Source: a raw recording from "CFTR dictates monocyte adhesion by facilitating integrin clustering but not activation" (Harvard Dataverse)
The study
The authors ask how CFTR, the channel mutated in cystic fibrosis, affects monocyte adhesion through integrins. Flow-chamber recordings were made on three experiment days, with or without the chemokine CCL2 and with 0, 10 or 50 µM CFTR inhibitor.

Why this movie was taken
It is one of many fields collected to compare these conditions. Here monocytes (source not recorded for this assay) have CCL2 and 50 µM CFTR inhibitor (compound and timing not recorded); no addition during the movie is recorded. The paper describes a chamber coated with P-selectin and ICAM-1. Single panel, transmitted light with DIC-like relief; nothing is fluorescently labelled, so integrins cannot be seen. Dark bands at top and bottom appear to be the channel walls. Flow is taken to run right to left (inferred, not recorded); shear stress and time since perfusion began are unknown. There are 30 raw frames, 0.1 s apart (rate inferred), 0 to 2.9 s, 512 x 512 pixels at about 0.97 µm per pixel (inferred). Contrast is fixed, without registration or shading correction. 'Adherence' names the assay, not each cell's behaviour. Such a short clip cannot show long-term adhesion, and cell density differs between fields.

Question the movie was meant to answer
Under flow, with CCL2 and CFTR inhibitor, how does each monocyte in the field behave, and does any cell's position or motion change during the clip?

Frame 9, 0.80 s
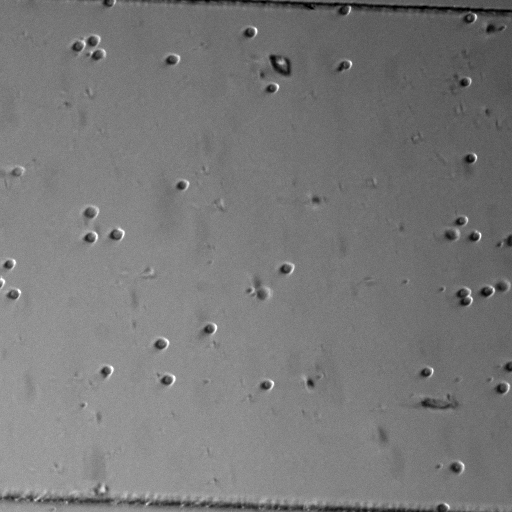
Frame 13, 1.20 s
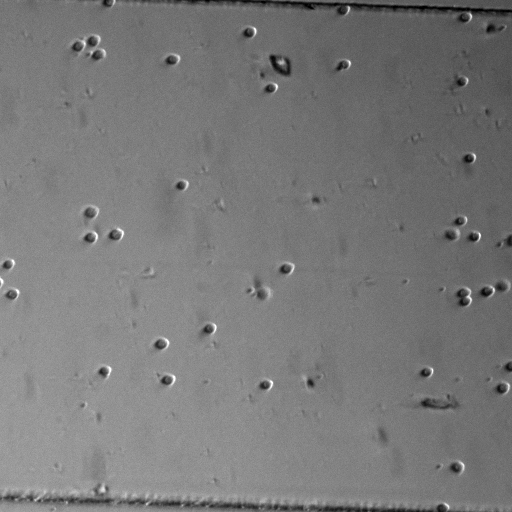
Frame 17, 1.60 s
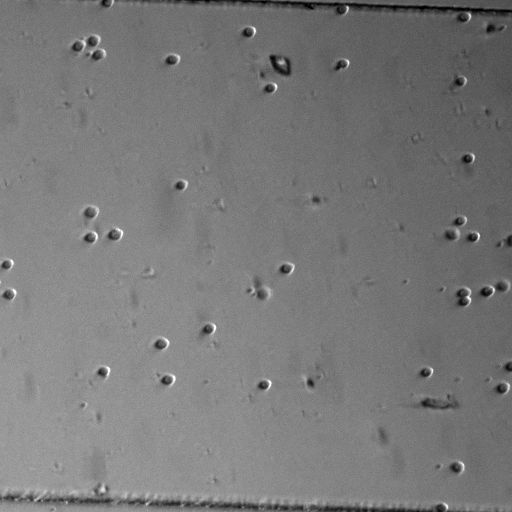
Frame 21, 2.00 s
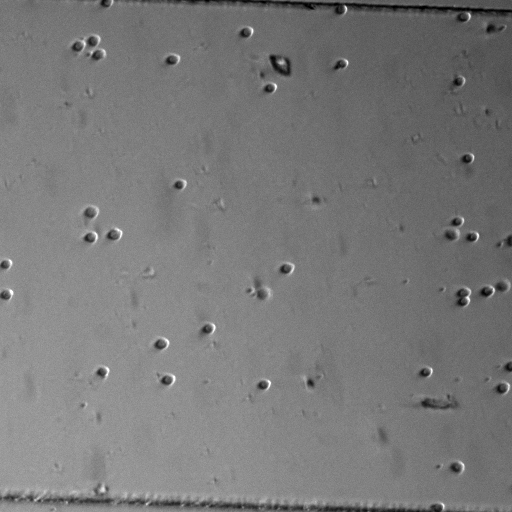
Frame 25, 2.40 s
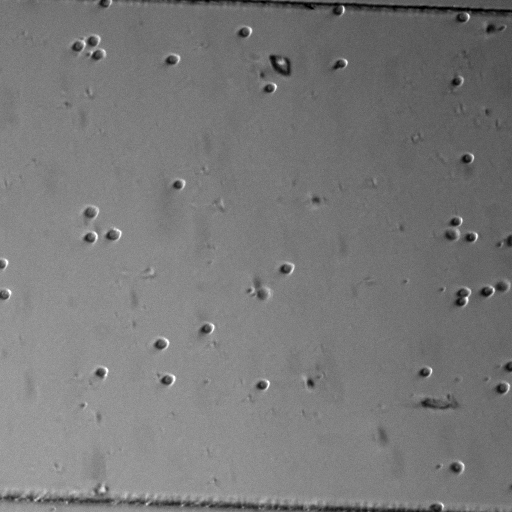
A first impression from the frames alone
A long, nearly constant 2 µm/s creep ends in a jump within one exposure. This monocyte slows at about 0.60 s, creeps at a nearly constant 2 µm/s for almost 2 s, then jumps. At 2.60 s it appears as two pale images about 9 µm apart, not as an even smear. That suggests two dwell positions joined by a very fast transit. The steady creep could be a rear membrane tether being drawn out under constant drag, or slow turnover of a few bonds. The jump would then be rupture of the last load-bearing attachment. Tether rupture is known to make rolling neutrophils jump, but no tether is resolved here. The slowdown alone would look like the start of integrin arrest, so a short clip ending at 2.5 s would have misclassified this cell.

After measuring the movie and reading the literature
Creeping monocyte lets go, lands beside a neighbour
One slowly creeping white blood cell suddenly lurched about 9 µm downstream and came to rest against a stuck neighbour; this is a known kind of jerky rolling, and what let go and what stopped it were not seen directly.

Two points cannot be tested here: what attachment failed, since nothing is labelled, and whether contact with a neighbour stopped the cell, since only 1 of 3 detected jumps has a neighbour in view.

The named monocyte slows, then creeps at 1.99 µm/s from frame 7 to frame 26 with 0.08 µm scatter about a line. This is ordinary here: other mobile cells in the field creep at 0.6-5.4 µm/s.

In frame 27 it appears as two pale images 8.6 µm apart. Two copies fit better than a smear (R2 0.695 against 0.637), and a mixture fits best. Simulated pure smears and pure two-dwell images fall on either side of the real frame, so the first reader's very fast transit between two clean dwells is too strong; there was appreciable motion during the exposure. The image could in principle come from frame averaging, but noise is independent between frames, blends fit badly, and a freely flowing cell leaves even streaks that abut across frames 7-9. The long exposure explains why a jumping cell appears pale and doubled. The 3 s excerpt hides what came before and after.

The second image lies about 13.5 px from an adherent cell directly downstream. Cells look about 13 px wide, and two other close pairs sit at 14.9 and 15.8 px. The mover then slides sideways and overlaps that cell. Contact probably limited the jump (about 60%). Against this, a cell in the no-CCL2, 50 µM inhibitor field 3 jumped and paused with no neighbour in view, and the left-edge cell of this movie paused about 19 px on, with its downstream side out of frame. A new substrate attachment is the main rival.

Release by failure of an attachment is likely (about 85%), but tether versus short bonds is undecided. A slight elongation of the mover (aspect 1.31 to 1.42) and a rear corner on the field 3 cell that vanishes after its jump are suggestive only.

Jumps occurred in 1 of 5 other movies and twice in this one, none in two untreated fields or two further CCL2 + inhibitor fields. Three events support no claim about CCL2, CFTR or integrins.

The nearest opened paper, PMC4928115, already shows jumps at tether breaks in rolling neutrophils on P-selectin. A monocyte landing at a neighbour is the only remaining detail. The source paper could not be opened. The event is real, known in kind and of low interest.

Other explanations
1. Rear tether ruptures and a second substrate attachment, not the neighbour, catches the cell. For: published jumps at tether breaks; 1 of 3 events paused with no neighbour in view and another with its downstream side out of frame. Against: here the stop coincides with contact distance. About 35%; the first reader's version, with tether, is within this.
2. Frame blending. Against: independent noise, bad blend fits, even streaks. Under 2%.
3. Flow pulse. Against: frame 27 step of other cells within range, though second-highest values are similar (0.46 against maximum 0.57). About 3%.
4. Hit by a free cell. Against: the revised streak search found streaks in this movie only in frames 7-9; out-of-focus cells could be missed. About 3%.
5. CFTR- or CCL2-specific failure of arrest. One named cell, 3 events, no label: untested.

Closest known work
PMC4928115 (opened, passages), the nearest: rolling mouse neutrophils on P-selectin make a forward microjump when a tether breaks; several breaks within about 0.5 s gave a very large jump. Same: sudden jump on P-selectin under flow. Differs: neutrophils, tethers seen, no obstructing neighbour. Left as new: only one monocyte example landing at contact with a neighbour, which is a detail.
PMC8230032 (opened, passages): review; jerky rolling, speeds down to 2 µm/s, jumps of about 2 µm. Differs: jump here 8.6 µm, tether unseen.
PMC3656870 (opened, passages): THP-1 monocyte tethers on VCAM-1 with MCP-1 (CCL2) by atomic force microscopy, with more tethers after MCP-1. Differs: cantilever retraction, not rolling in flow; other integrin.
PMC3281875 (opened, passages): flow near adherent cells; tumour cells captured on the downstream side of an adherent neutrophil. Differs: here the stop is on the upstream side.
PMC8280113 (opened, passages): tethers and slings in leukaemic cells. Differs: ligand imaging.

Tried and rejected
Frame interpolation, stage motion, field-wide surge, and pure smear or pure two-dwell models of frame 27 (simulation, a check, supports neither alone). First chain tracker stuck at zero shift, replaced. A fit script returned nothing and was rerun. First streak detector masked bottom rows and had too high a threshold; revised. Most other jump calls of the coarse linker in crowded fields were not reproduced by the pale-frame search; one edge exit (untreated field 1, frame 28) rejected by eye. Field 3 blend fit not background-corrected and not used. 'Stop mainly by contact' lowered after finding no neighbour in the field 3 event.

